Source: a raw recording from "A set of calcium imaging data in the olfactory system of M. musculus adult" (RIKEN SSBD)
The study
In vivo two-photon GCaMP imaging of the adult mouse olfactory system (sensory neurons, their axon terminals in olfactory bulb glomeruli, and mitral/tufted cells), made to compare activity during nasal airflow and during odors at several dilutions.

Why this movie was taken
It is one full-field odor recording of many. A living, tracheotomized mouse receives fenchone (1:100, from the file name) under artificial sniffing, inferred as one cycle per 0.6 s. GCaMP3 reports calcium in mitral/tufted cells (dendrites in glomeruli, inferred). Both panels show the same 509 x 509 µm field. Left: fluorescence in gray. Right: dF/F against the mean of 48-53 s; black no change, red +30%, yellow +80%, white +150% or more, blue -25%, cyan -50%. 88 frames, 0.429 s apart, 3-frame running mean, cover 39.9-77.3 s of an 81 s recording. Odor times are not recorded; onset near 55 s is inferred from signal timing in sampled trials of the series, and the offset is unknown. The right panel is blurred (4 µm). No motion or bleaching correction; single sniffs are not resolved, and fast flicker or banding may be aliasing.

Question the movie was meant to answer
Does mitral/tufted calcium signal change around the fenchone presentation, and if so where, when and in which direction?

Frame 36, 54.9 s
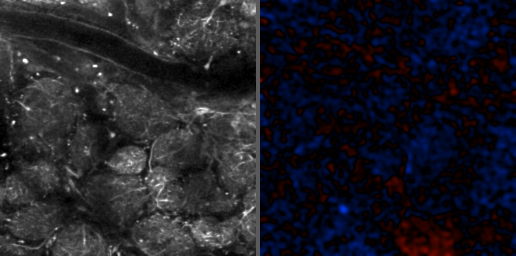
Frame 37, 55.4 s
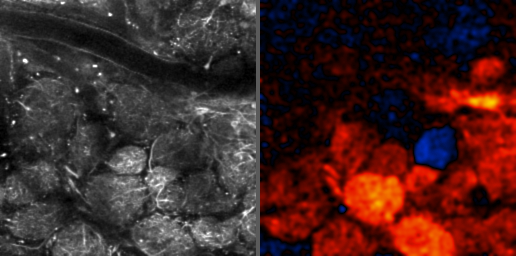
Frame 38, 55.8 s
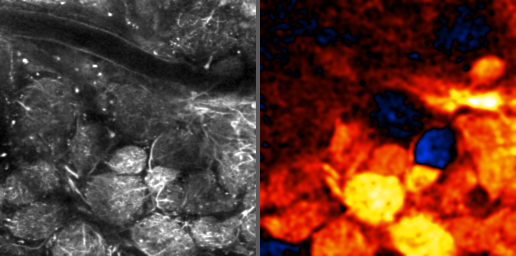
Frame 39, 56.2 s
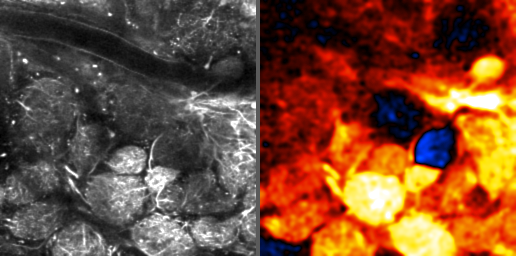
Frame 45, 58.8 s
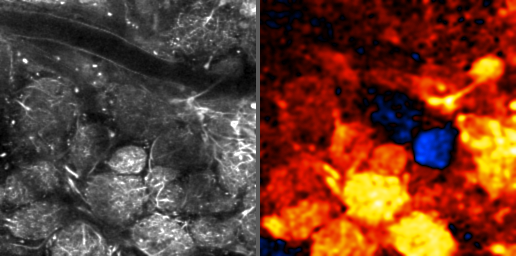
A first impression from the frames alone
One mitral/tufted channel stays suppressed for the whole response, confined to its own border. Seen: calcium falls as a block at 55.4 s, stays about 13-20% below baseline while adjoining tufts rise by tens of percent, and is near neutral by 68.3 s. The fall outlasts the brief excitation of the wedge-shaped glomerulus beneath it. My notes also measured a reduced sniff-beat waver here during the odor, returning afterward. Known: suppressed mitral/tufted calcium often accompanies reduced glutamate release. Inference: fenchone may remove airflow-driven receptor input to this channel (receptor antagonism or presynaptic inhibition), since a generic surround would be expected to respond to neighbouring activity and to cross borders. Lateral inhibition targeted to this glomerulus remains possible.

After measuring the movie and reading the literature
One smell channel goes quiet during fenchone
While most measured glomeruli in this mouse brain field light up to fenchone, one dims within its own border and loses most of its faint sniffing rhythm, then recovers, in all three recordings available; why is untested.

The cause cannot be tested in these files: there is no air-only trial, receptor-terminal or glutamate recording, drug, spike or airflow trace. What can be tested holds.

When fenchone arrives, most measured glomeruli brighten. One, just right of the compact bright glomerulus, darkens as a block. Of 16 tissue regions placed by hand, it alone falls strongly and stays low, in 3 of 3 trials. The fall appears at 55.4 s, is nearly gone by 68.2 s and is followed by an overshoot of about 12%. With the outline taken from a different trial each time, the falls are 27%, 31% and 26%, and every quadrant falls. The colour panel suggests 12-18%; the true size depends on an unknown offset.

Image shifts are below half a pixel. The dark vessel lumen brightens in 3 of 3, so stray light would hide the fall. Frame averaging blurs onset and shrinks the beat equally throughout; it cannot make a glomerulus-shaped fall.

The sniff-beat claim also holds. Sniffing every 0.6 s should alias to 0.66 Hz, and a frequency scan peaks there in 3 of 3. The beat falls 60-66% in odor and returns. In equal windows its pre-odor and odor ranges do not overlap. Of five regions with a strong beat beforehand, only this one loses most of it. The likeliest reading is that the odor quiets activity that sniffing sustained. That is inference; the small remaining beat may be neighbour light.

Some results qualify the finding. The upper-left neighbour dips 2-6% in 3 of 3, and a bottom-right glomerulus dips in 1 of 3. The wedge below never fully returns to baseline in the odor period average. My idea that other falls are merely invisible is only partly right: four other beating regions brightened at onset.

The reader favours lost receptor input because a surround should cross borders. That is weak, since tuft calcium stops at a glomerular border whatever inhibits it, and losing the beat does not locate the cause. Literature pulls both ways. Suppressed mitral/tufted calcium was rarely seen with increased glutamate (PMC8059884). GABA-B block left suppression intact, against the presynaptic version (PMC8578712). I put bulb inhibition at 0.5, receptor-level loss at 0.32 and presynaptic inhibition at 0.1; these rest on literature, not the movie.

The nearest opened paper, PMC8578712, already shows suppressed and excited tufts in one field. What is new is one fenchone glomerulus, 3 of 3 trials, one field. The source article could not be opened and the record is silent. Terminal imaging of this glomerulus with air-only trials would decide.

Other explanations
1. Lost receptor drive by antagonism or inverse agonism at the olfactory receptor (about 0.32, untested). For: mean and beat fall together; suppressed M/T calcium can accompany suppressed glutamate; inhibitory odor responses were detected in OSN glomeruli (PMC7335155). Against: inhibition of M/T or external tufted cells would lower mean and beat too, so the beat does not locate the cause; no OSN data.

2. Presynaptic GABA-B inhibition of receptor terminals (about 0.1, untested). Against: M/T suppression persisted under GABA-B block; presynaptic inhibition is reported as largely intraglomerular, which needs input G may not have.

3. Artefact (about 0.04): motion, absorption, detector undershoot, display. Against: <=0.35 px, IoU 0.87-0.92, lumen rises in 3 of 3, beat lost as well. A hemodynamic share is not formally excluded.

4. Uniform surround inhibition (about 0.04). Against: 4 of the 5 ROIs with a strong pre-odor beat, where a fall should be visible, brighten at onset in 3 of 3, though direct excitation could mask it there. The reader's rule that a surround must cross borders remains weak, because tuft calcium is glomerulus-bounded whatever the source.

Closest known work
Nearest opened: PMC8578712, M/T GCaMP6f tuft responses under anesthesia, with excited and suppressed glomeruli in one field; suppression persists with GABA-B block and is lost with APV+NBQX. Differs: drugs, odor.

PMC8059884 (opened): glutamate and M/T tuft calcium in the same glomerulus. Same: glomerular suppression during odor (1.8% of pairs anesthetized, 21% awake). Differs: glutamate sensor, odors.

PMC6597857 (opened): artificial inhalation; odor-linked M/T suppression sparse (9% of mitral, 2% of superficial tufted responses); visibility depends on baseline activity; some clean-air responses.

PMC11908152 (opened): suppressed M/T glomeruli over concentrations, awake.

PMC7335155 (opened): OSN antagonism in mixtures; notes inhibitory responses in glomeruli.

PMC6367436 (opened): sparse strong lateral inhibition, spikes and optogenetics.

PMC6474342, Economo 2016, selective inhibition among glomeruli: not open, known only through citations; possibly closer still. Inagaki 2020: cited only. PMC7744338: not open.

Left as new: only this fenchone case, with mean and sniff-alias loss together in one glomerulus, 3 of 3 trials.

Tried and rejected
Rejected: motion; random noise (split-half correlation 0.92-0.99 in main); stray-light darkening (lumen rises 3 of 3); selection bias from drawing the mask on the same trial (independent masks give -26 to -31%); unequal window length as cause of beat loss (equal windows do not overlap); beat loss as mere dimming (beat falls 60-66%, F about 25-28%).

Processing: the 3-frame running mean blurs onset and shrinks the beat, but equally before, during and after; it cannot create the fall. The 4 um blur is small beside a roughly 80 um glomerulus. The baseline window does not explain it: G is only about 2-3% low in 40-48 s. The excerpt omits the first 39.9 s and last seconds, so slow recovery is unseen. Offset and gamma change the percentage.

Went against my earlier reading: the idea that 'only one' reflects visibility is only partly right, since 4 other ROIs with a strong pre-odor beat could show a fall and instead brightened at onset.

Not excluded: phase change or stray light in the residual beat, hemodynamic share.

